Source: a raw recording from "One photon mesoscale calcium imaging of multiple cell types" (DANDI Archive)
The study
One-photon widefield calcium imaging of the dorsal cortex of mice with GCaMP6 in one neuron class: excitatory neurons (imaged awake and anaesthetised) or PV, SOM or VIP inhibitory interneurons (awake). The collection was made so that cortex-wide activity can be compared across brain states and cell types.

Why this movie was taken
It is one awake recording of mouse SLC12, with GCaMP6 in excitatory neurons; the same mouse was also recorded anaesthetised. No stimulus or behaviour is recorded, and the clip was not chosen for its content. Both hemispheres are seen from above, front at the top. Left: 470 nm fluorescence, vessels dark. Right: 470 nm dF/F minus 395 nm dF/F (the 395 nm reference is largely calcium-insensitive), relative to each pixel's median in the clip, from -2.1% (black) to +3.6% (white); brighter means more calcium. The signal is pooled; single cells are not resolved. Each wavelength was imaged at 10 Hz; 3 raw frames are averaged per frame, giving 200 frames about 0.3 s apart (0 to 59.7 s). The right panel is smoothed; motion and bleaching are uncorrected. Vessel-shaped changes and flicker outside the brain are residual blood or movement signals. Scale not reliably recorded.

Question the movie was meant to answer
How does pooled excitatory calcium activity vary over time and across the two hemispheres in an awake mouse?

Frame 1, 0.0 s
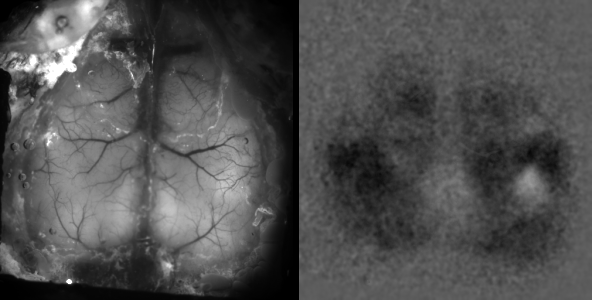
The mouse's dorsal cortex is a sheet of interconnected areas: frontal motor areas at the front, somatosensory areas laterally, visual areas behind, and retrosplenial cortex beside the midline. Its excitatory neurons, mostly glutamatergic pyramidal cells, send axons within and between areas and, through the corpus callosum, to the other hemisphere. When they fire, calcium enters through voltage-gated channels and binds GCaMP6, so each pixel sums cell bodies, dendrites and axons from many neurons. The indicator decays more slowly than spikes, so the signal follows population activity over tenths of a second. With no stimulus recorded, the movie probes ongoing awake activity, which in other mice often tracks movement and arousal and is largely bilateral.

At this moment much of the excitatory network is in a relative lull: frontal and lateral, probably somatosensory, territories in both hemispheres lie below their clip medians. This roughly matched lull suggests shared drive. Posterior midline cortex, probably retrosplenial, stays near or slightly above its median. One compact patch in right posterolateral cortex is clearly raised without an equal partner on the left, suggesting local sensory or association activity, although a residual blood or movement signal cannot be excluded from one frame. Low signal here means less calcium than usual, not silence.

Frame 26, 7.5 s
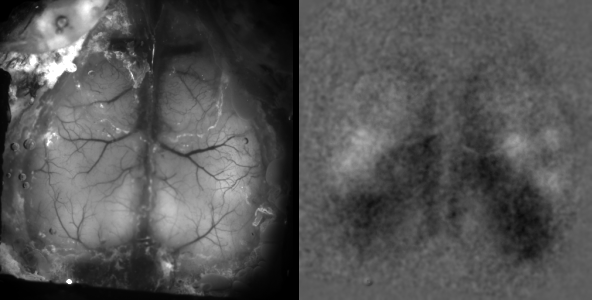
The excitatory network emerges from a nearly cortex-wide lull into fast, mostly bilateral patterns, most lasting only 0.3–0.6 s. From 0.3 to 3.0 s almost all areas lie below their medians, the average reaching about 1% down, while small lateral patches, probably in barrel or neighbouring somatosensory cortex, flash and fade within the low. The right patch seen at 0.0 s has a left partner by 0.3 s, so that asymmetry was transient. Slow uncorrected drift may deepen the early low, but its lifting by 3.6 s, as paired lateral patches strengthen, points to a real change.

At 4.2 s calcium bursts in paired posterior midline, probably retrosplenial, cortex while lateral cortex is low. At 4.8 s lateral and frontal areas are active, more on the right, and by 5.1 s activity has moved to medial sensorimotor and parietal cortex.

Retrosplenial cortex then falls steeply, to about -2% at 6.3 s. It recovers by 7.2 s, while the low spreads to oblique parietal and posterolateral bands still present at 7.5 s behind raised somatosensory areas. Callosal coupling and shared thalamic or arousal input could synchronise the hemispheres; lost excitation or added inhibition could produce the dip. Movement is a plausible but unrecorded driver.

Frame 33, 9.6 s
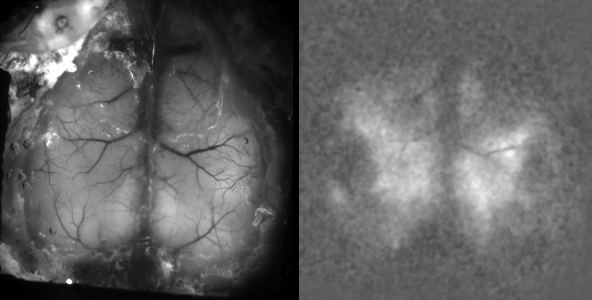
The excitatory network shifts from lateral to medial cortex, ending in the broadest bilateral rise so far. The posterior low at 7.5 s eases over about half a second, then medial parietal and posterolateral areas dip again at 8.4 s. Anterolateral, probably whisker or face somatosensory, cortex becomes active by 9.0 s. It strengthens by 9.3 s, much more on the left, while right posterior cortex is low, so the hemispheres can differ briefly even within a paired pattern.

By 9.6 s, calcium rises on both sides across medial sensorimotor, parietal and probably retrosplenial cortex, while lateral sites fall back towards their medians. This resembles the lateral-to-medial switch near 5.1 s. Corticocortical spread or successive thalamic drive could produce it, perhaps as whisking gives way to body movement; 0.3 s sampling cannot separate these. The vessel-shaped trace shows some blood or movement residue, but the broad parenchymal rise probably reflects mainly neuronal calcium.

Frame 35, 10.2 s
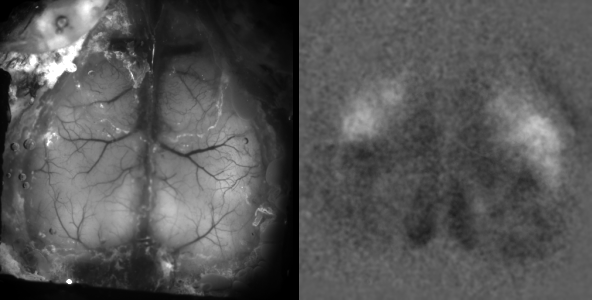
The broad medial activation is very brief, and excitatory activity settles back into paired anterolateral cortex. Calcium across medial sensorimotor and parietal areas falls most of the way within 0.3 s. A streak in right posteromedial, probably parietal or medial visual, cortex outlasts its left counterpart at 9.9 s, then largely fades. By 10.2 s both probable retrosplenial strips lie well below their medians, a dip about half as deep as the one at 6.3 s, while anterolateral patches, probably face or whisker somatosensory cortex with adjoining motor cortex, stay raised on both sides.

So rapid a fall suggests many pyramidal neurons cut their firing together, letting calcium be cleared and GCaMP6 unbind; it is faster than most blood-volume changes, though movement could contribute. Local inhibition or withdrawn thalamic or corticocortical drive could end the burst. The persisting lateral pair probably reflects continuing orofacial or whisker-related input, but behaviour is unrecorded. Retrosplenial and lateral sensorimotor networks are engaged in opposite directions here; because only small anterolateral foci accompanied the 6.3 s dip, whether this opposition is a rule remains open.

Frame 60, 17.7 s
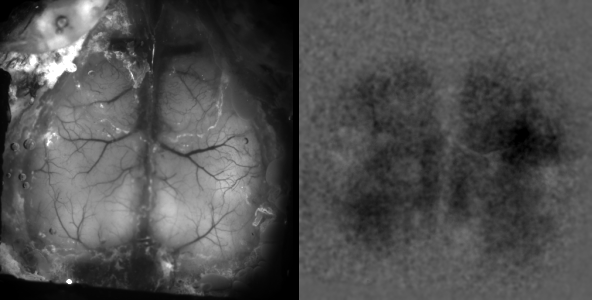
The excitatory network sinks into a posterior and then nearly cortex-wide low, rebounds through barrel and retrosplenial cortex, and ends in a long anterolateral trough and a broad lull. Both retrosplenial strips fall to about -2% at 10.8 s, and by 11.1 s nearly all cortex is low. A compact right lateral, probably barrel, patch is active alone at 11.4 s but has a strong left partner by 11.7 s, so one-sided drive lasts about one frame before activity is shared.

Retrosplenial calcium rises strongly from 12.0 s, and at 12.6 s it is raised together with anterolateral bands, so their opposition at 10.2 s is not fixed. The bands burst at 13.2 s, then stay low from 13.8 to 16.5 s, deepest at 15.3 s with frontal cortex, while retrosplenial cortex is slightly raised. Barrel-area patches flash within this trough, on the left at 15.6 s and on both sides at 16.2 s, so neighbouring territories receive separate drive.

Medial sensorimotor cortex is active at 16.5 s, but by 17.7 s most areas are low, most deeply in right lateral somatosensory cortex. Lost whisker or orofacial drive, or falling arousal, could withdraw excitation this widely. The anterolateral trough is slow enough for incompletely corrected blood-volume changes to deepen it.

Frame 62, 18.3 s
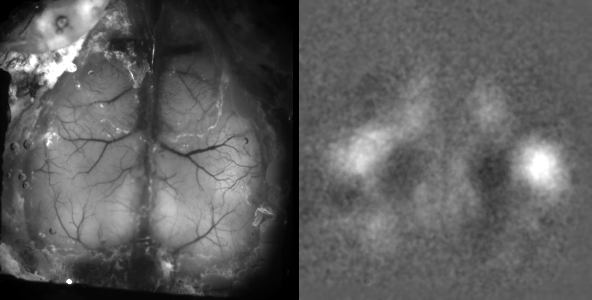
The excitatory network leaves its lull by reactivating specific areas in sequence. At 18.0 s calcium rises in left lateral, probably barrel, cortex and in paired posterior midline, probably retrosplenial, areas, while right somatosensory cortex stays deeply low and the low area spreads medially. By 18.3 s a compact right lateral patch has jumped from below its median to the strongest signal in the cortex. The left patch now extends toward frontal cortex, both hemispheres show a weaker frontal rise, probably in whisker motor cortex, and the retrosplenial rise has faded.

Callosal conduction takes only tens of milliseconds in other mice, so a right side that lags by roughly 0.3 s probably received its own thalamic drive, perhaps from whisker movement. Barrel-to-motor projections could recruit the frontal areas. The medial parietal lows beside both patches could reflect local inhibition or weak input; vessel-edge residue suggests that blood or movement exaggerates the right-sided low at 18.0 s.

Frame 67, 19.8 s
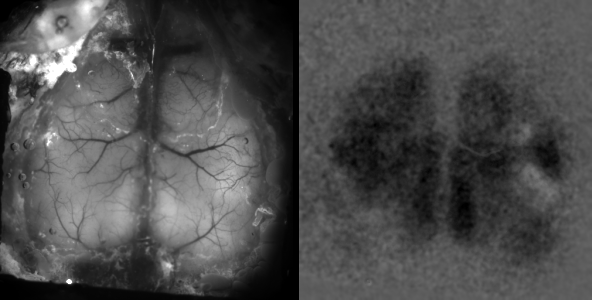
The excitatory network completes another lateral-to-medial shift, then collapses into an almost cortex-wide trough. By 18.6 s the right barrel-area burst has ended and both anterolateral bands are below their medians, while paired medial sensorimotor, probably limb or trunk, areas and retrosplenial strips are raised. The medial pair dims, then peaks at 19.2 s with paired posterior, probably visual, areas, while the outer edges of the anterolateral bands briefly rise above their medians and barrel areas stay low. By 19.5 s the medial pair is fading, and the anterolateral bands have dropped back into a deep low.

At 19.8 s calcium is low across frontal, somatosensory and retrosplenial cortex on both sides. Unlike the trough at 15.3 s, this one includes retrosplenial cortex; mainly a small right posterolateral territory stays raised. Such a synchronous fall probably reflects shared withdrawal of thalamic or arousal drive, or recruited inhibition, on top of medial activity already waning. Vessels and midline change less than the surrounding tissue, which favours a neuronal source, though blood or movement may exaggerate the drop.

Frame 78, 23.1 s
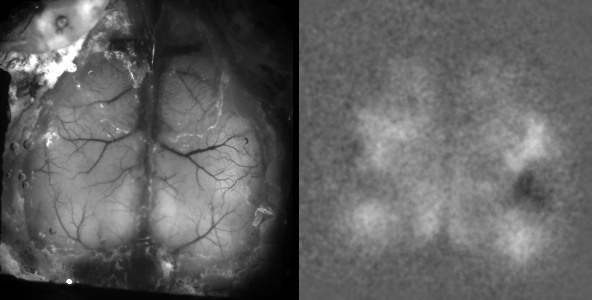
The excitatory network leaves the trough through successive paired activations, ending in a broad rise. At 20.4 s anterolateral, probably orofacial or whisker somatosensory and adjoining motor, cortex is strongly active on both sides while everything behind stays low. By 21.0 s that burst is over and both retrosplenial areas sink deeply, so their dip here outlasts lateral activation. Paired posterior, probably visual, areas rise by 21.9 s while sensorimotor cortex is low.

At 22.5 s right lateral, probably barrel, cortex falls far below its median with no left equivalent. By 23.1 s that site is raised, with a smaller low just behind it, amid bilateral somatosensory, visual and retrosplenial activity. A one-sided, rapidly reversing trough suggests local inhibition or a brief loss of thalamic drive, perhaps followed by rebound; its compact, non-vascular shape makes blood signal a weaker explanation. Renewed arousal or movement could drive the broad recovery, but neither was recorded.

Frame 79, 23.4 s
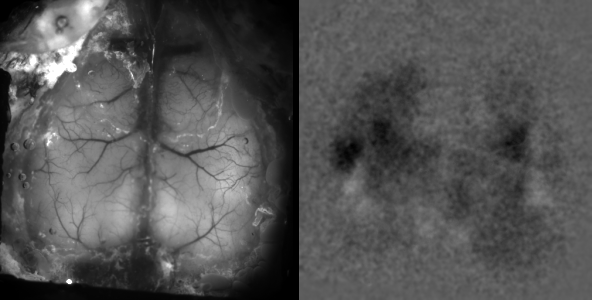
The excitatory network ends its broad activation within 0.3 s and falls into a bilateral sensorimotor low. Calcium drops from above to below the median in lateral somatosensory cortex on both sides. The fall is wider on the left, where it reaches frontal cortex and has two deep lateral foci; on the right it is deepest just medial to the probable barrel patch that was active at 23.1 s, while the centre of that patch falls only back to about its median. Right posterior, probably visual, cortex also turns low, while the left falls less. Retrosplenial and medial frontal areas stay near their medians, so this is not the cortex-wide trough of 19.8 s.

The small right-sided low behind the barrel patch has become shallower, with slightly raised tissue at its lateral edge. Recruited inhibition or lost thalamic drive probably silenced the recently active populations; movement could exaggerate so fast a fall. The 23.1 s rise now looks like a brief burst, which weakens my suggestion of an arousal-driven recovery.

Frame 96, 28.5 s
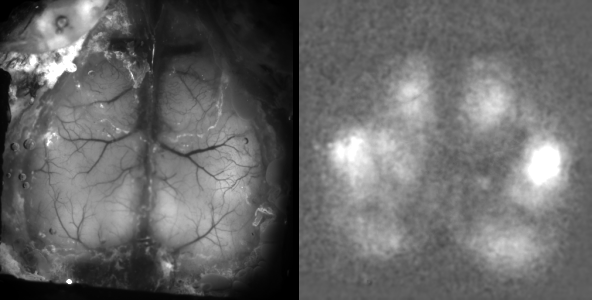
The excitatory network repeatedly engages paired anterolateral–frontal arcs, passes through opposing somatosensory patterns, then builds from the barrel areas into a widespread rise. From 23.7 to 24.9 s mirrored arcs through anterolateral, probably orofacial, and frontal motor cortex are strongly active, apart from a lapse at 24.3 s; retrosplenial foci join at 24.0 s. Shared orofacial or whisker drive could produce so persistent a bilateral pattern.

At 25.2 s paired medial sensorimotor, probably limb, areas are active while lateral, probably barrel, cortex is deeply low on both sides. By 25.8 s the left lateral area has risen but the far-lateral right remains low. The anterolateral bands return at 26.1 s, vanish as both retrosplenial strips dip at 26.4 s, and are deeply low at 27.3 s.

Both barrel areas are raised at 27.9 s, and the left stays active at 28.2 s. Only at 28.5 s do frontal, probably whisker motor, areas rise, with both barrel areas near the display limit and posterior, probably visual, cortex active. Barrel activity thus leads frontal activity by 0.3–0.6 s. Mouse whisker motor cortex is densely innervated by whisker somatosensory cortex (PMC5196025), so corticocortical recruitment is plausible, as is whisking with raised arousal, though neither was recorded.

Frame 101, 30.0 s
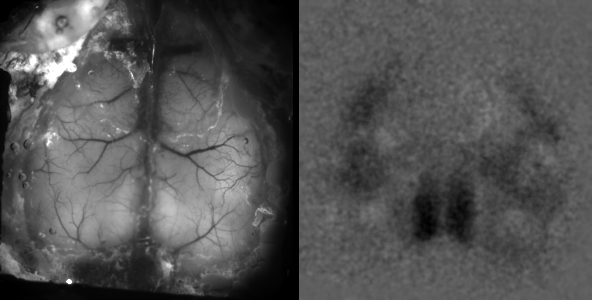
The excitatory network spreads its burst forward and medially, collapses, re-ignites anterolateral cortex once more, and ends with a selective retrosplenial trough. At 28.8 s calcium is high through anterolateral, frontal and medial sensorimotor cortex on both sides; the left barrel focus of 28.5 s has faded, while on the right the peak has moved forward and barrel cortex is still raised. By 29.1 s most of this has collapsed, and left barrel cortex is deeply low.

At 29.4 s anterolateral, probably orofacial, cortex flares again on both sides, separated from raised posterolateral cortex by a low barrel strip. Such sharp, mirrored borders suggest separate thalamocortical drives, with local inhibition or adaptation suppressing the recently active barrel neurons. The anterolateral bands turn low at 29.7 s, while posterolateral areas stay mildly raised.

By 30.0 s both retrosplenial areas drop deeply as most lateral lows become shallower. This dip comes about 0.6 s after the second anterolateral flare, so delayed inhibition or withdrawn input is plausible, although at 20.4 s a dip accompanied such activity. Vessel residue at 28.8 s shows some blood or movement contribution, and midline sinus signal could deepen the trough.

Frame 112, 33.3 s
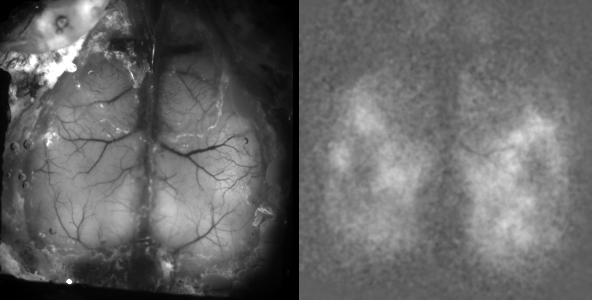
The excitatory network alternates between neighbouring sensorimotor territories, then ends in a broad bilateral rise. By 30.6 s the retrosplenial trough has largely recovered, and paired anterolateral, probably orofacial, bands are active. They become deeply low by 31.2 s as the probable barrel areas behind them rise. This burst is not followed by an equally deep retrosplenial dip in the sampled frames, which weakens the fixed delay I suggested at 30.0 s.

A wide frontal and somatosensory low at 31.8 s, deepest on the right, gives way within 0.3 s to paired barrel strips and medial frontal, probably secondary motor or cingulate, activity. Corticocortical links could join these sites, perhaps during whisking. By 32.7 s both are quiet, with right barrel cortex deeply low.

At 33.3 s somatosensory, parietal and visual areas rise together, more on the right, while midline retrosplenial cortex lags. Shared thalamic or arousal drive is plausible; the vessel trace shows that blood or movement contributes.

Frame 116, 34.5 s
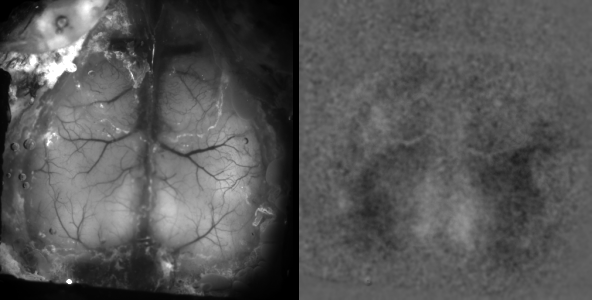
The excitatory network contracts its broad rise into paired sensorimotor bands, then reverses the balance between lateral and retrosplenial cortex. By 33.6 s activity is concentrated in anterolateral and lateral, probably orofacial and barrel, cortex, strongest on the right, where a small posterolateral focus also persists. By 33.9 s mirrored arcs link these areas to frontal, probably motor, cortex, a pattern that shared orofacial or whisker drive could produce.

As the arcs fade at 34.2 s, both retrosplenial areas drop deeply. This revives the idea of a dip following anterolateral activity, though not as a fixed rule. The midline between the two strips darkens less, which argues against a sinus signal alone. By 34.5 s retrosplenial cortex has rebounded above its median while posterolateral somatosensory and parietal cortex falls, more on the right.

Brief inhibition followed by release, or returning thalamic or cortical input, could explain the rebound. Its speed favours neuronal calcium over slow blood-volume change, though vessel residue shows some contamination.

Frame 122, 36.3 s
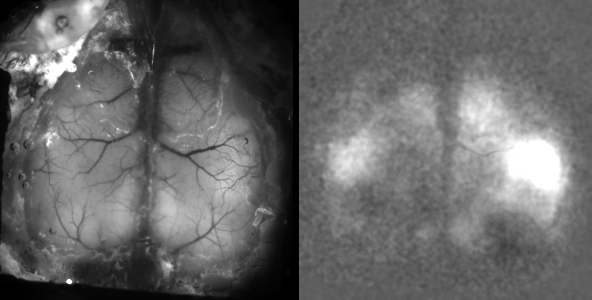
The excitatory network builds a bilateral lateral–frontal burst that ends strongly biased to the right. The retrosplenial rebound of 34.5 s proves fleeting: both strips fall deeply at 34.8 s, then recover by 35.1 s. With only weak anterolateral activity beforehand, this dip weakens the idea that it needs a preceding anterolateral burst.

At 35.4 s, frontal, lateral somatosensory and retrosplenial areas rise together while posterolateral cortex stays low. Activity then concentrates in paired lateral, probably barrel, areas through 36.0 s as retrosplenial calcium wanes. By 36.3 s the right focus has spread medially and reached the display limit, and right frontal, probably whisker motor, cortex has strengthened; the left focus has dimmed.

Whisker-related thalamic drive, amplified by recurrent barrel–motor excitation, could produce this build-up. The opposite left–right changes suggest a right-biased input or unequal local inhibition rather than simply shared drive. Low right posterior, probably visual, cortex and the compact foci argue against uniform blood or movement signal, despite vessel residue.

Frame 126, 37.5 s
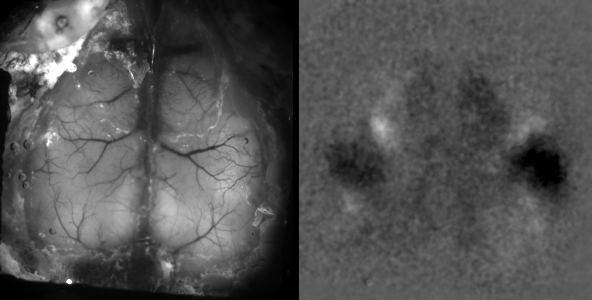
The excitatory network hands its lateral burst to medial and frontal cortex, then leaves the barrel areas in a deepening trough. By 36.6 s the right-biased burst has ended, and paired medial sensorimotor, probably limb, areas and frontal areas are active. At 36.9 s this activity is broad and nearly symmetrical, while both probable barrel areas are already below their medians, the left more deeply, and posterior midline cortex dips mildly.

Medial and frontal activity fades by 37.2 s, apart from a focus just medial to right barrel cortex. By 37.5 s medial frontal cortex is low and both barrel troughs have widened, the right reaching the display floor; small raised areas persist along their front edges.

The deeper final trough follows the stronger burst, so activity-recruited inhibition, adaptation or thalamocortical depression is plausible. However, its growth over about 0.6 s at the burst site also fits incompletely corrected functional hyperaemia, which may deepen it despite its non-vascular shape.

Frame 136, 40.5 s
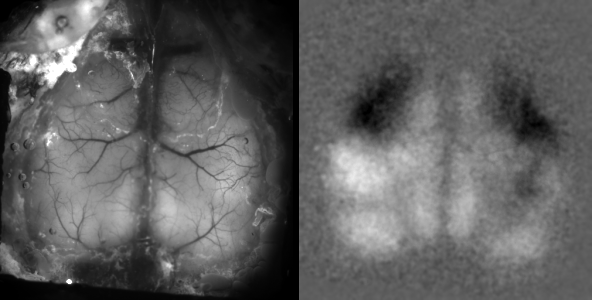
The excitatory network flips its barrel areas between trough and burst several times while retrosplenial cortex becomes repeatedly active, and ends in a broad posterior rise. By 38.1 s both barrel areas and the posterolateral cortex behind them are strongly active while anterolateral, probably orofacial, cortex is low. Reversal within 0.6 s weakens the hyperaemia I proposed at 37.5 s. The barrel areas are low again by 38.4 s, as local inhibition or synaptic depression after a burst could produce.

Paired retrosplenial areas surge at 38.7 s, weaken through 39.6 s as a frontal–lateral trough deepens on both sides, and surge again by 39.9 s. At 40.2 s both barrel areas burst about equally beside deeply low anterolateral cortex, a mirrored border. By 40.5 s visual and medial frontal areas have joined the retrosplenial rise and left barrel cortex stays active, but right barrel cortex has already fallen to its median, so the asymmetry is a difference in burst duration. Retrosplenial activity mostly coincides with low anterolateral cortex here, perhaps as orofacial drive falls and midline association input rises. The darker midline between the retrosplenial strips argues against a sinus signal.

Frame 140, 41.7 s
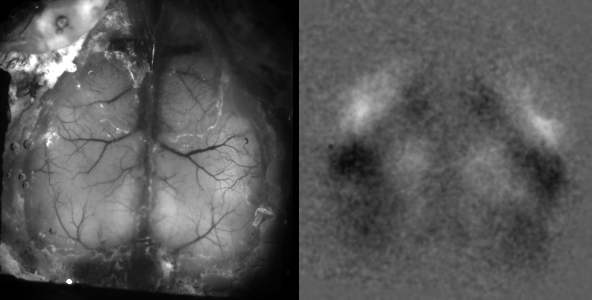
The excitatory network breaks up its broad posterior rise, then briefly re-engages retrosplenial cortex before activity passes to the anterolateral bands. By 40.8 s most of that rise has collapsed, leaving small medial sensorimotor and right posterolateral foci. At 41.1 s a deep frontal–lateral trough takes in both barrel areas, while posterior retrosplenial and visual cortex stay raised. The retrosplenial rise extends forward along both strips and peaks at 41.4 s, consistent with spread through local excitatory connections or with successive thalamic or visual-area inputs.

Anterolateral, probably orofacial, cortex rebounds within the same 0.3 s, so the retrosplenial–anterolateral opposition I described at 40.5 s does not persist. By 41.7 s the retrosplenial burst is over, while the bands stay active beside deep barrel lows and posterolateral, probably visual, cortex falls. Separate orofacial drive with lateral inhibition could sharpen that mirrored border. Reversals this fast and regional favour neuronal calcium over slow blood-volume change, though movement could contribute.

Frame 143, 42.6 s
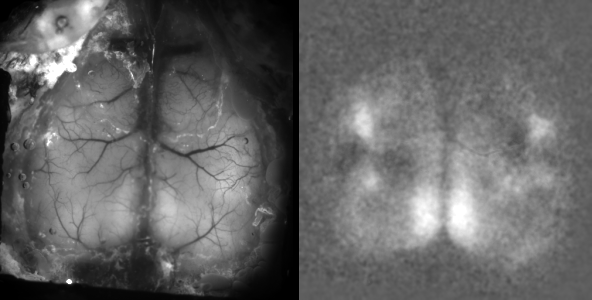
The excitatory network drops its anterolateral activity and rebuilds a strong, paired retrosplenial burst. By 42.0 s the probable orofacial bands have faded and right frontal–lateral cortex is deeply low, while a compact patch at the back of left barrel cortex, or just behind it, is active without a right partner. Local thalamocortical drive could produce this; by 42.3 s the patch is an oblique strip between two lows, which suggests surround inhibition, and it then dims.

Retrosplenial calcium is faintly raised posteriorly at 42.0 s, rises along both strips by 42.3 s and concentrates posteriorly by 42.6 s, the right reaching the display limit. Shared thalamic, hippocampal or visual-area input, amplified by recurrent excitation, could drive this build-up. Visual cortex rises weakly, and compact anterolateral foci return on both sides, so retrosplenial and anterolateral areas are again co-active. The darker midline argues against a sinus signal, though a vessel trace shows some blood or movement residue.

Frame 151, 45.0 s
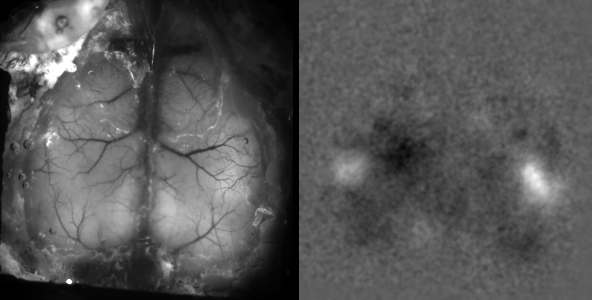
The excitatory network alternates between retrosplenial and medial sensorimotor bursts, then leaves paired barrel foci in a mostly low cortex. At 42.9 s retrosplenial calcium halves while medial sensorimotor, probably limb, areas rise and anterolateral bands turn low. Retrosplenial cortex surges again at 43.2 s, as strongly as at 42.6 s, alongside barrel areas, the left more active; recurrent excitation or repeated thalamic or hippocampal drive could re-ignite it. Activity covers somatosensory, parietal and visual cortex at 43.5 s, then contracts to two compact limb foci by 44.1 s; the right one outlasts the left at 44.4 s. Limb movement or posture-related thalamic drive could produce this, with inhibition sharpening the foci, though behaviour is unrecorded.

At 44.1 s both retrosplenial areas are deeply low without strong anterolateral activity, further weakening the link I proposed between them. By 44.7 s limb activity has collapsed and weak anterolateral arcs appear, more clearly on the right. At 45.0 s probable barrel foci are raised on both sides, the right more strongly, suggesting new whisker-related drive. The left limb area is deepest where it was most active, fitting recruited inhibition or adaptation, although delayed hyperaemia could deepen it.

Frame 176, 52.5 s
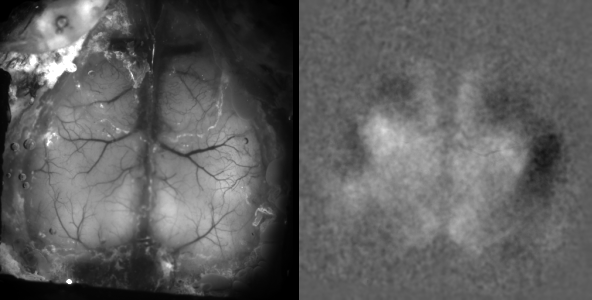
The excitatory network alternates between anterolateral–frontal and posterior or medial patterns, interrupted by a cortex-wide trough. Paired barrel areas are active at 45.3 s. By 45.9–46.2 s frontal and anterolateral areas rise with visual and then retrosplenial cortex, while oblique strips between them, probably limb and adjoining barrel cortex, stay near or below their medians. At 47.1 s retrosplenial, parietal and visual areas burst as anterolateral cortex turns low; that activity fades by 47.4 s.

A deep lateral low at 47.7 s is followed at 48.6 s by a trough across nearly all cortex, with right frontal–lateral tissue at the display floor, suggesting lost arousal or thalamic drive, or widespread inhibition. Barrel areas rebound within 0.3 s, more on the right. At 50.1 s anterolateral, frontal and retrosplenial areas are strongly co-active, this time without visual cortex; they are clearly not fixed opponents.

Right barrel cortex bursts alone at 51.0 s, and by 51.3 s has a left partner and retrosplenial activity. At 52.5 s medial sensorimotor cortex is broadly active, strongest in a left focus, while right barrel cortex is deeply low without an equal left trough. Recruited inhibition or synaptic depression could follow its burst, though delayed hyperaemia and movement, indicated by vessel residue, may contribute.

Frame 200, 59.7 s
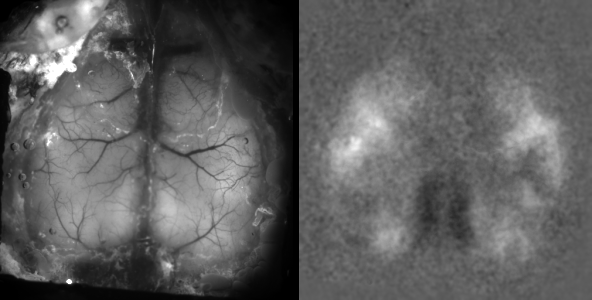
The excitatory network moves through another trough to a single cortex-wide rise, then shifts backward and returns to paired lateral bands. Anterolateral bands lead a broad activation at 52.8–53.1 s. At 53.7 s both barrel areas are active, the right more strongly, while the left limb focus has become low. Anterolateral cortex then sinks at 54.0 s, and at 54.3 s most cortex is low, with deep troughs in left barrel cortex and both retrosplenial areas.

Anterolateral arcs at 54.9 s give way to medial sensorimotor and frontal activity by 56.1 s, when retrosplenial areas dip again. At 57.3 s essentially all cortex is raised, strongest in right barrel cortex, but the rise lasts only one 0.3 s frame; brief arousal or movement-related drive is plausible. At 58.5 s limb, parietal and visual areas are strongly active, more on the right, while barrel cortex is slightly low. Visual activity outlasts the rest, staying strong through 59.4 s as lateral cortex recovers, perhaps through successive thalamic drives or corticocortical spread. Vessel residue shows some blood or movement contribution.

At 59.7 s lateral bands and small visual foci are raised as retrosplenial cortex dips mildly. Its dips thus accompany different sensorimotor patterns. Across the clip, mostly bilateral activity keeps changing territory, with brief one-sided biases.

